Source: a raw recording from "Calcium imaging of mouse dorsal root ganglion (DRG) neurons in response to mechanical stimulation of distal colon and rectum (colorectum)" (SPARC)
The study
The authors remove the colorectum with its spinal nerves and dorsal root ganglia (DRG), keep them alive in warm Krebs solution, and image ganglion neurons while stimulating the gut mechanically (distension, mucosal shear) and then chemically, to characterize colorectal afferents and map them across ganglia.

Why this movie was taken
It is one of many routine recordings across animals, ganglia and stimuli, not chosen for what it shows. It films an L2 DRG from a female mouse, 18.2 weeks, saline group. VGLUT2 sensory neurons express GCaMP6f (brighter when calcium rises); only a small share of a ganglion's neurons serve the colon. The stimulus, read from the file name, is probably graded distension (15 to 60 mmHg); onset times are not recorded. Top: widefield fluorescence, reduced in size. Bottom: the same field aligned, showing each spot's rise over baseline relative to its surroundings (black none, white 4%), lightly smoothed; it hides field-wide changes, and focus shifts, movement, debris or dust can light it up. 175 frames, about 35 s (timed from this mouse's other recordings), one frame in 12 kept, so brief events can be missed. Scale not recorded.

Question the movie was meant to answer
Do any neurons in this ganglion change their calcium signal during the recording, and if so where and when?

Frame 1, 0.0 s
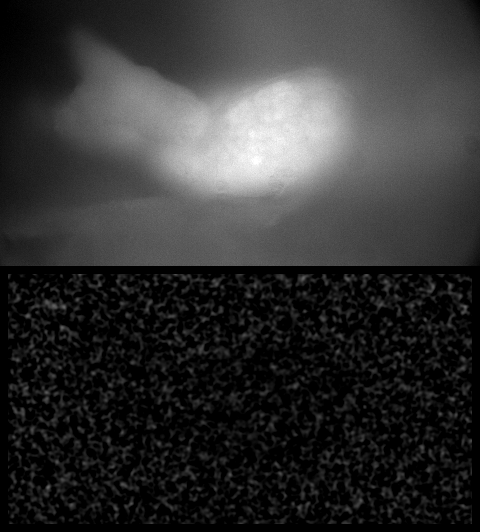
An L2 dorsal root ganglion is sitting at rest with its colorectal nerve supply still attached. Its neurons are pseudounipolar: each soma gives off one axon that splits into a branch to the periphery and a branch to the spinal cord. Gut stretch opens mechanically gated channels in afferent endings, and if spikes form they travel along the axon and can invade the soma, where voltage-gated calcium channels admit calcium. GCaMP6f in the VGLUT2 neurons reports that entry, rising over tens to hundreds of milliseconds and decaying more slowly. Distension, the probable stimulus, therefore tests which somata belong to stretch-sensitive colonic afferents. Few are expected, since most L2 neurons serve other targets such as skin and muscle.

The packed somata make the oval ganglion body the brightest tissue, while the paler trunk joining it is probably nerve or root, where thin axons carry less indicator. One spot in the ganglion outshines its neighbours, perhaps a neuron with high GCaMP expression or raised resting calcium; static brightness cannot show that it is firing. The change map holds only fine noise, with no soma-sized rise within the ganglion, so no neuron is detectably active above baseline yet. A ganglion-wide shift would not appear in this map.

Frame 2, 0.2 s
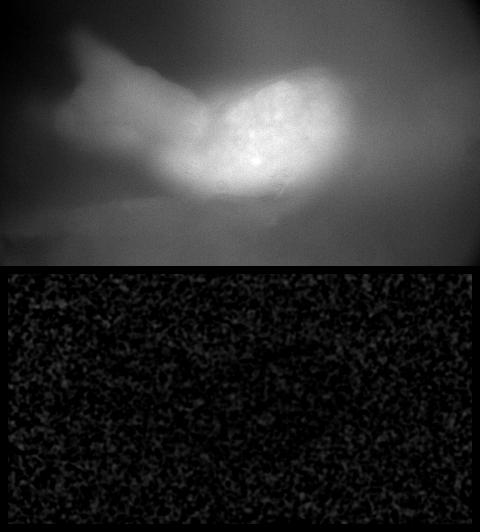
The ganglion's neurons stay at rest over this fifth of a second, and no soma shows a detectable calcium rise. GCaMP6f rises fast enough that a burst invading a soma early in this interval should already have begun to brighten it. However, the change map still holds only fine grain, fainter than before, with no soma-sized patch inside the ganglion. Either the gut has not yet been stretched or none of the neurons in focus carries that signal; with onset unrecorded, the frames cannot separate these. In a similar preparation, a single spike raised a ganglion soma's GCaMP6f signal by more than 3% [PMC6513768], so even one spike in a sharply focused soma should stand out from this grain. Activity in deeper, blurred somata could stay hidden.

The brightest spot in the ganglion persists without a matching rise in the map, which fits steady indicator level or resting calcium better than a new burst of firing.

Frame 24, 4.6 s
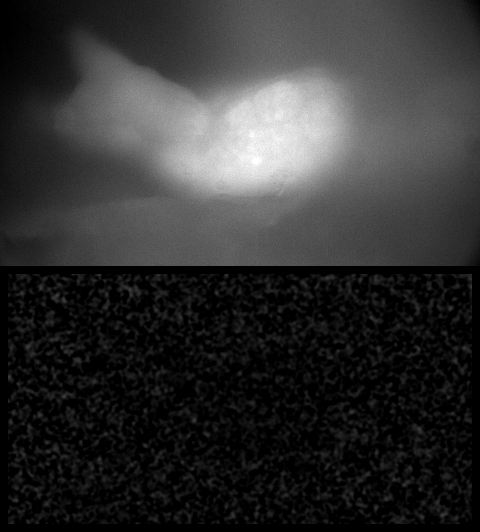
The ganglion's neurons remain quiet across these four seconds, with no soma in focus holding a detectable calcium rise. The samples are about 0.2 s apart, and in a similar preparation a spike's GCaMP6f signal took one to two seconds to return to baseline [PMC6513768]. Even a lone spike in a sharply focused soma should therefore light several samples, and none does; deep, blurred somata remain untested.

If the gut is already being stretched, silence here is plausible. Tracing in other mice places colorectal afferents in T10 to L1 and L5 to S1 ganglia [PMC12401814], so L2 lies at the edge of that supply. In the splanchnic pathway, low-threshold muscular stretch afferents are only about 10% of mechanosensitive units, and serosal and mesenteric endings need noxious distension [PMC6288476]. Equally, distension may not have begun.

A faint patch comes and goes beside the far tip of the trunk, outside the ganglion body, clearest near 3 and 4 s and gone by 4.6 s. In tissue this dim, slight movement explains it better than a neuron. The bright spots in the ganglion hold their brightness.

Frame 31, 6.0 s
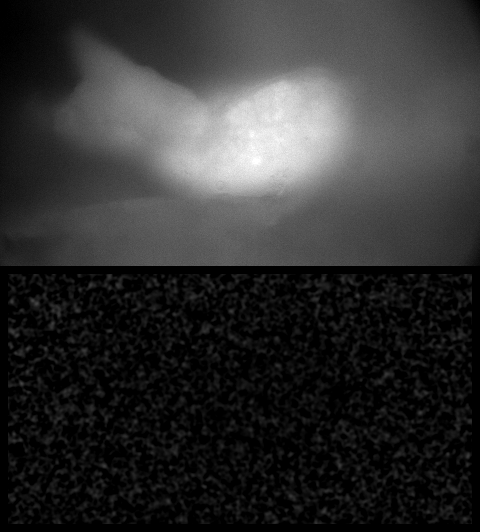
The ganglion's neurons stay quiet, and no soma in focus shows a lasting or brief calcium rise. A soma invaded by spikes should stay lit for several samples as calcium is cleared and GCaMP6f decays. None does, so any firing here must lie in somata too deep or too blurred to show it.

The faint patch beside the far tip of the trunk returns from 4.8 to 5.4 s, jumps along the tissue edge between 5.0 and 5.2 s and has gone by 5.6 s. Because it persists over several samples, random noise is less likely, but a soma cannot change place like this. Passing debris or slight sway of the dim tissue edge is more likely, so the patch is not evidence of an afferent firing. Whether distension is pulling on the tissue cannot be told from this.

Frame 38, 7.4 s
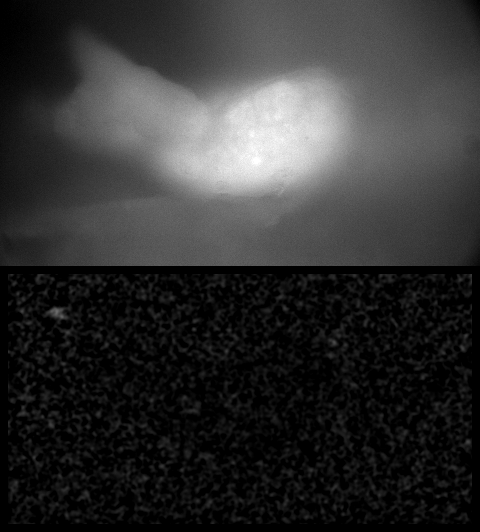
The ganglion's neurons remain quiet, with no soma in focus showing a sustained calcium rise. By 7.4 s a very faint speck appears at the ganglion's margin away from the trunk. It is barely above the grain and has not lasted over several samples, so it cannot yet be called a response; a burst invading a soma there should keep it lit in the next samples.

The patch beside the trunk's far tip brightens at 6.2 to 6.4 s, fades by 6.8 to 7.0 s and returns at 7.2 to 7.4 s in nearly the same place. This recurrence makes passing debris, which I suggested earlier, less likely than repeated sway of the trunk's loose edge, perhaps driven by bath flow. It lies in the dim surroundings rather than among packed somata, and neither gut stretch nor axonal firing is needed to explain it.

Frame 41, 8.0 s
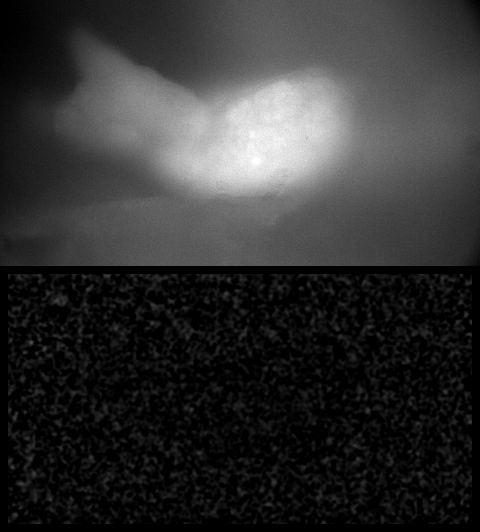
The ganglion's neurons still show no calcium rise that can be called a response. The speck at the ganglion's far margin is gone by 7.6 s. Since GCaMP6f in ganglion somata takes one to two seconds to return to baseline after a spike [PMC6513768], a single-sample flicker is better read as noise than as a soma invaded by spikes.

A second very faint patch, within the ganglion near its junction with the trunk, can be picked out from 7.4 to 7.8 s and is lost by 8.0 s. It is no stronger than the grain at the same spot a second earlier and has no soma outline, so chance noise is the better reading. Only a clear return at the same place would make it a candidate neuron.

The patch beside the trunk's tip fades by 7.8 s and returns weakly, displaced, at 8.0 s, which again suits a swaying tissue edge.

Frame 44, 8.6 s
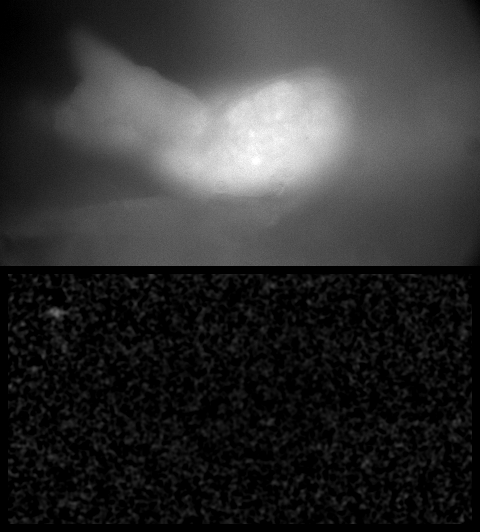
The ganglion's neurons stay quiet, and none shows a detectable calcium rise. The faint candidate near the junction with the trunk does not return in any of the samples up to 8.6 s, so the case for a neuron there weakens. A few spikes followed by calcium clearance are not excluded, but an afferent driven by sustained stretch would probably have kept firing or fired again.

The only clear change is again beside the trunk's far tip, where the patch is lost in the grain at 8.2 s and comes back brighter at 8.4 and 8.6 s. It now sits slightly to one side of its 8.0 s position, with a darkened area about where it lay before. A paired gain and loss like this is what a small displacement of dim tissue or floating material would give, whereas calcium entering a fixed soma should brighten one place. Movement therefore remains the better reading, and whether the bath or gut stretch drives it is unknown.

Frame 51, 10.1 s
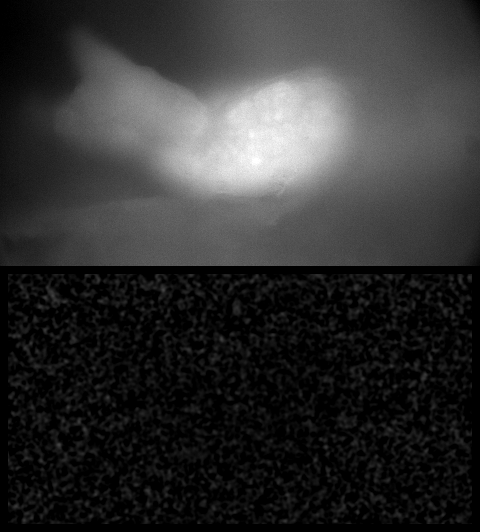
The ganglion's neurons remain quiet, and no soma in focus shows a calcium rise through 10.1 s. Neither the candidate near the junction with the trunk nor the speck at the far margin has returned. Together with the earlier silence, this argues against any afferent in focus firing strongly and continuously, as a slowly adapting stretch-sensitive neuron would during a held distension. It does not show that the colonic afferents are insensitive: distension may not have started, or their somata may lie out of focus or outside this ganglion.

Beside the trunk's far tip, the patch weakens at 8.9 and 9.1 s, is lost by 9.3 s, reappears as a faint arc at 9.7 s and is gone again by 9.9 s. Its changing shape still suits moving tissue or material better than calcium in a fixed soma. The ganglion's bright spots persist without a matching rise, so they give no evidence of new firing.

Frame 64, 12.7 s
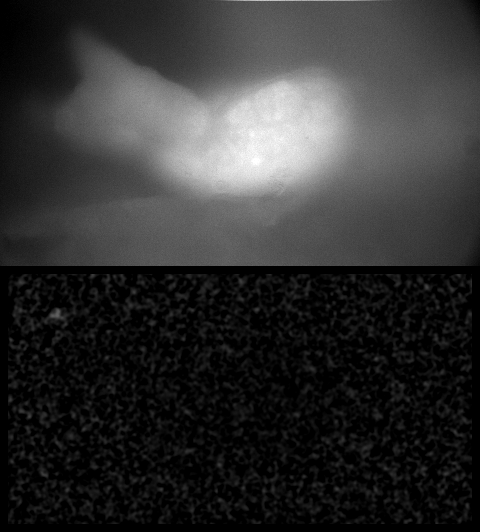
The ganglion's neurons remain quiet through 12.7 s, and no soma in focus shows a calcium rise. The change map over the ganglion stays at fine grain throughout, and neither earlier candidate returns, so both are now better treated as noise.

The somata and the fine creases along the ganglion's lower-lying margin, probably its connective-tissue capsule, stay equally sharp. The focal plane therefore holds steady, and the silence is not caused by somata drifting out of focus. It still applies mainly to superficial neurons, because deeper somata are blurred throughout.

Beside the trunk's far tip, the patch returns faintly at 10.7 to 10.9 s, strongly at 11.5 to 11.9 s, in a shifted place at 12.3 s and again at 12.7 s. It still wanders, and it keeps returning about once a second. Movement of loose tissue or material remains likelier than an afferent soma, and it does not reveal whether distension has begun.

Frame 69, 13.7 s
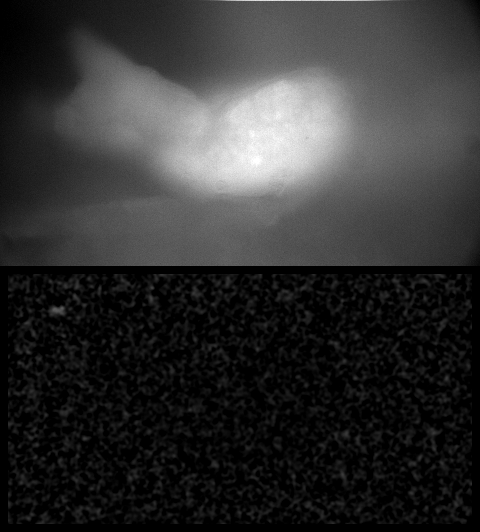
The ganglion's neurons remain quiet through 13.7 s: no soma in focus shows a calcium rise, and the bright spots persist without a matching change. The capsule creases and somata keep the same sharpness, so this silence is not explained by a change of focus.

Beside the trunk's far tip, the patch fades at 12.9 s, lingers faintly and displaced at 13.1 s, is lost at 13.3 s, then rebuilds from 13.5 s to a brighter spot at 13.7 s. Its recent peaks, near 5.2, 6.4, 7.4, 8.6, 9.7, 10.7, 11.7, 12.7 and 13.7 s, come at an almost regular interval of about one second. The isolated tissue has no heartbeat or breathing, and colonic contractions are usually slower, so pulsing bath flow is a plausible driver, though that is a guess. A rhythmically bursting neuron could also repeat, but its soma should stay in place.

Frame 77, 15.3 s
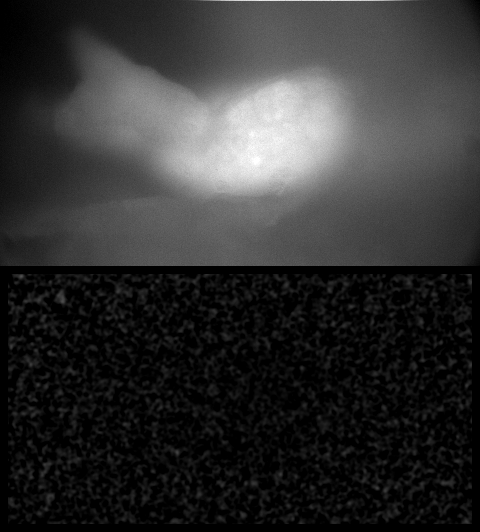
The ganglion's neurons remain quiet through 15.3 s. No soma in focus gains calcium, and the bright spots keep their places without a matching rise. The ganglion's overall signal is steady to within about 0.2%, so no broad change in calcium across its neurons is apparent either. Since about 13 s the ganglion has been displaced very slightly, by a few hundredths of a soma's width; so small a shift could come from the gut, the bath or the mount.

Beside the trunk's far tip, the patch fades at 13.9 s, is nearly lost at 14.1 to 14.3 s, rebuilds as a streak by 14.7 s, then vanishes by 15.1 s. At 15.3 s a fainter patch lies next to the streak's position, about where the map was darkest at 14.7 s. This exchange strengthens the case for tissue or material rocking back and forth over a firing soma, which would brighten and decay in one place. The peak about a second after that at 13.7 s fits the rhythm, but its driver remains a guess.

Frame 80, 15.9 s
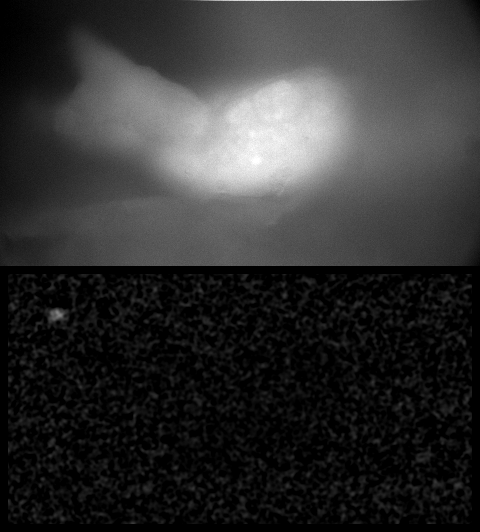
The ganglion's neurons remain quiet through 15.9 s: no soma gains calcium, and over the packed somata the change map holds only grain. The bright spots hold their places and sharpness while the very slight displacement continues, so it neither hides nor mimics a response.

Beside the trunk's far tip, the faint patch stays put from 15.3 to 15.5 s with a dark area at its edge. By 15.7 s it is gone from there and a new patch lies a short way along the tissue edge, brightening in place by 15.9 s. Two successive samples of brightening could resemble calcium building up in a soma, but the jump before it, in a place that has lit and darkened repeatedly, keeps rocking tissue or material the better reading. This return, a little over a second after the streak at 14.7 s, fits the rhythm and still does not reveal whether distension has begun.

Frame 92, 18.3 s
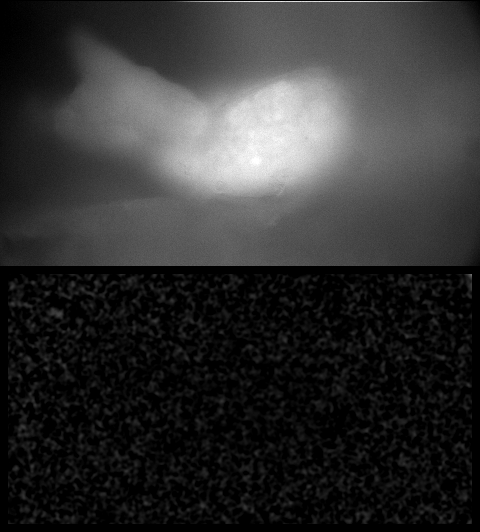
The ganglion is displaced at about 18.1 s, and none of its neurons in focus gains calcium as it moves. The tissue shifts as a whole, by a small fraction of a soma's width, and the image border and one corner change with it. Gut distension pulling through the attached nerves is a plausible cause, and so are bath flow or handling; the move alone does not separate them. Only grain lies over the packed somata, which stay in focus.

Beside the trunk's far tip, the patch is lost by 16.3 s, returns from 16.7 to 17.1 s with a bright peak at 16.9 s, is absent by 17.5 s, then returns at 17.9 s, is brightest at 18.1 s and fades at 18.3 s. These returns fall in nearly the same place, so position alone no longer argues against a fixed, repeatedly firing soma. Still, the loss from its 15.9 s brightness into the grain within 0.4 s is fast for a ganglion soma, whose GCaMP6f signal needs one to two seconds to recover [PMC6513768]. With its earlier jumps and paired dark areas, this keeps rocking tissue or material likelier.

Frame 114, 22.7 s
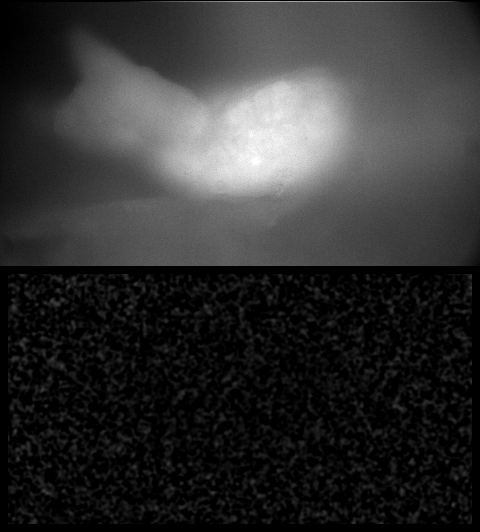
The ganglion holds its displaced position through 22.7 s, and no soma gains detectable calcium. The shift that began at 18.1 s has now lasted more than four and a half seconds. That is close to the five-second pressure steps used in a similar preparation [PMC6513768], so a distension step pulling on the nerves is a good candidate, though no pressure record confirms it. Faint arcs begin to show near the junction with the trunk; they are probably dust on the optics, which seems to move when the aligned tissue has shifted. If this is a step, neurons in focus stay silent during it: samples 0.2 s apart would catch even one spike of the size reported there.

Beside the trunk's far tip, the patch returns at 19.3 s, then at 20.1 to 20.7 s with a jump and a dark area alongside, splits into two faint spots near 21.2 s, and returns at 22.1 s before fading to the grain by 22.7 s. A single fixed soma would not split like this, and the spacing stays near one second, which again favours rocking tissue or material.

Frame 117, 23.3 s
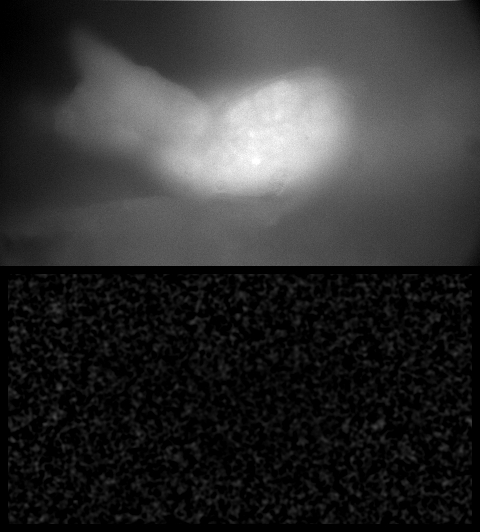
The ganglion moves most of the way back towards its resting position by 22.9 s, and no neuron in focus responds as it does so. The displacement lasted about 4.7 s with an abrupt start and end, as a pressure step pulling on the nerves would give; bath flow or handling remains possible. An afferent that fires when stretch is released should brighten here, and none does.

The grain is finest over the packed somata, probably because brighter tissue has less relative photon noise. A soma-sized rise there should therefore stand out better than in the dim surroundings, although out-of-focus light from the rest of the ganglion would dilute a weak response.

Beside the trunk's far tip, only traces barely above the grain appear at 23.1 and 23.3 s, too weak to call a return. Specks beyond the ganglion's opposite end are no stronger than the grain around them.

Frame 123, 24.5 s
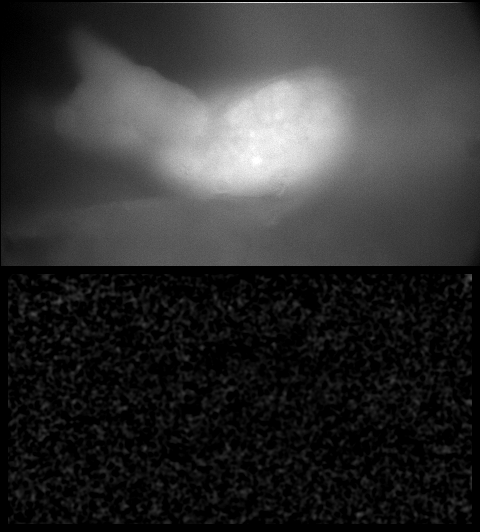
The ganglion is displaced again at 24.5 s, about 1.6 s after the last displacement ended, and its neurons remain quiet: only grain lies over the packed somata, and none builds up calcium across these closely spaced samples. The image border is offset further than before, so this shift already exceeds the last. A second, stronger pull from the gut would do this, as in a series of rising pressure steps; bath flow or handling could also do so.

Beside the trunk's far tip, a streak brightens from 23.5 to 23.7 s and weakens by 23.9 s. A rounder faint patch then lies slightly to one side at 24.1 and 24.3 s, before sinking towards the grain. This out-and-back path over about 0.8 s supports rocking tissue or material over a fixed, firing soma, and fits the rhythm.

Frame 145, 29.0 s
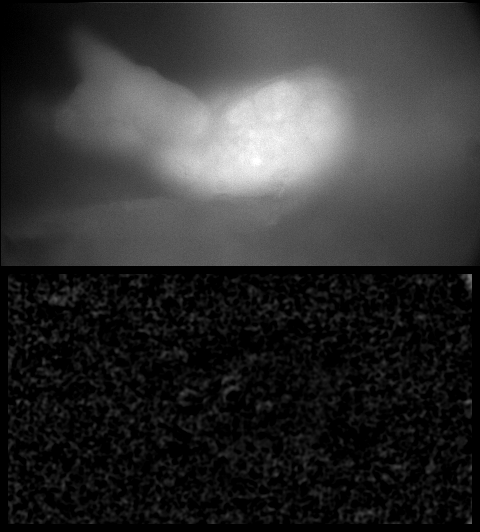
The ganglion stays displaced from 24.5 to 29.0 s, by roughly a tenth of a soma's width, and no soma shows a calcium rise. This is the larger of two displacements of nearly equal length, so rising pressure steps in the gut pulling through its nerves are the likeliest cause, though bath flow or handling is not excluded. Trunk and ganglion move together, which suits a shift of the whole preparation better than a tilt.

From about 24.7 s, faint crescents appear together near the junction with the trunk and persist to 29.0 s. They look like sustained activity but are not neurons: each is one side of a faint ring paired with a dark side, and similar rings lie outside the tissue. This is dust on the optics, left behind when the tissue moved. Calcium entering a soma should fill its cytoplasm.

The largest local rises in the ganglion, under 1%, lie on these rings. Beside the trunk's far tip, the patch changes from separate spots to a broader haze, which still suits moving loose tissue better than a firing afferent.

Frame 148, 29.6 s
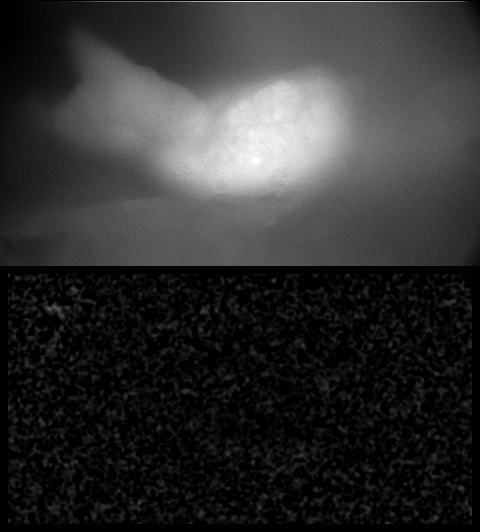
The ganglion starts to settle back at 29.4 s after about five seconds of displacement, and still no soma shows a convincing calcium rise. The crescents near the junction with the trunk persist at 29.2 s, weaken together at 29.4 s and are nearly gone by 29.6 s, while the brightened image corner fades and the border offset shrinks. Independent neurons clearing calcium would probably fade at different rates and would not take the image edge with them, so this shared reversal confirms dust and movement. About five seconds with a quick start and end again matches a pressure step, which makes gut distension the likeliest driver without proving it. If so, neither the stretch nor its release fired any neuron in focus.

Only grain lies over the bright somata. Beside the trunk's far tip, a spot brightens into an irregular streak by 29.6 s, again more like loose tissue or material moving than a soma filling with calcium.

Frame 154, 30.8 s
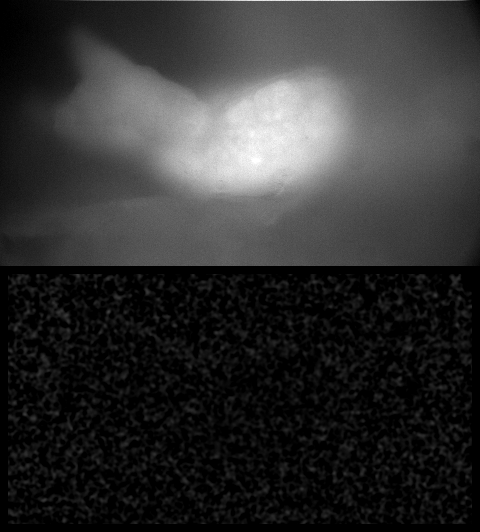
The ganglion's neurons remain quiet through 30.8 s, with no soma gaining calcium now that the five-second displacement has ended. The border offset is gone by 30.0 s and the crescents fade into the grain soon after, but the tissue does not settle quite where it began: about half of the last displacement remains. Stretched nerves or a gut that has not fully emptied would recoil slowly like this, though slow drift of the mount is equally possible. The somata and capsule creases stay as sharp as before, so focus does not explain the silence. If the displacement was a pull from the gut, neither it nor its release was followed by detectable firing in focus.

Beside the trunk's far tip, the patch holds to 29.8 s, sinks into the grain by 30.2 s, returns at 30.6 s and is nearly gone at 30.8 s. That last loss, within one sample, is fast for calcium clearance in a sensory soma, and the roughly one-second spacing again fits rocking tissue or material.

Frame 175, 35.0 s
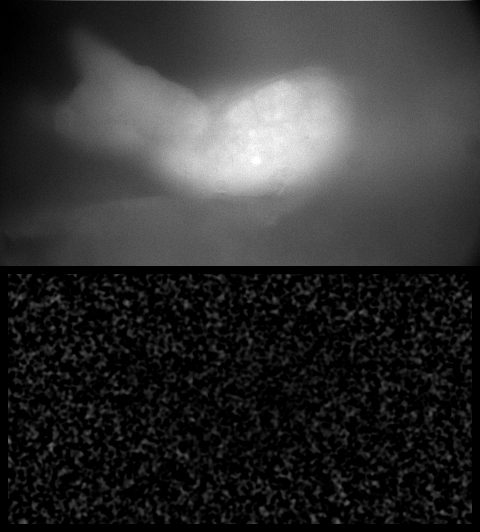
The ganglion's neurons stay quiet to the end of the recording, and no soma in focus gains calcium. At 35.0 s the grain strengthens across the whole field, including dim areas without packed somata. Neurons firing together would light separate somata, so noise is likelier, probably because smoothing has fewer neighbouring frames at the end, as at 0.0 s.

Beside the trunk's far tip, the patch keeps its rhythm, returning near 31.6, 32.6 and 33.8 s with weaker displaced spots between, sinking into the grain at 34.2 s and returning once more at 34.8 s. This again favours moving tissue or material.

Over 35 s, then, no neuron shows a convincing response; the clearest changes were movement. The two displacements near 18 to 23 s and 24.5 to 29.5 s look like distension steps, so the gut was probably stretched. If it was, no superficial soma in focus belonged to an afferent that fired: one spike, at the 3% or more reported in a similar preparation [PMC6513768], would have stood out. Few or no colonic neurons in an L2 ganglion make that plausible. Deep somata remain untested, and without a pressure record this is not evidence that colonic afferents ignored stretch.

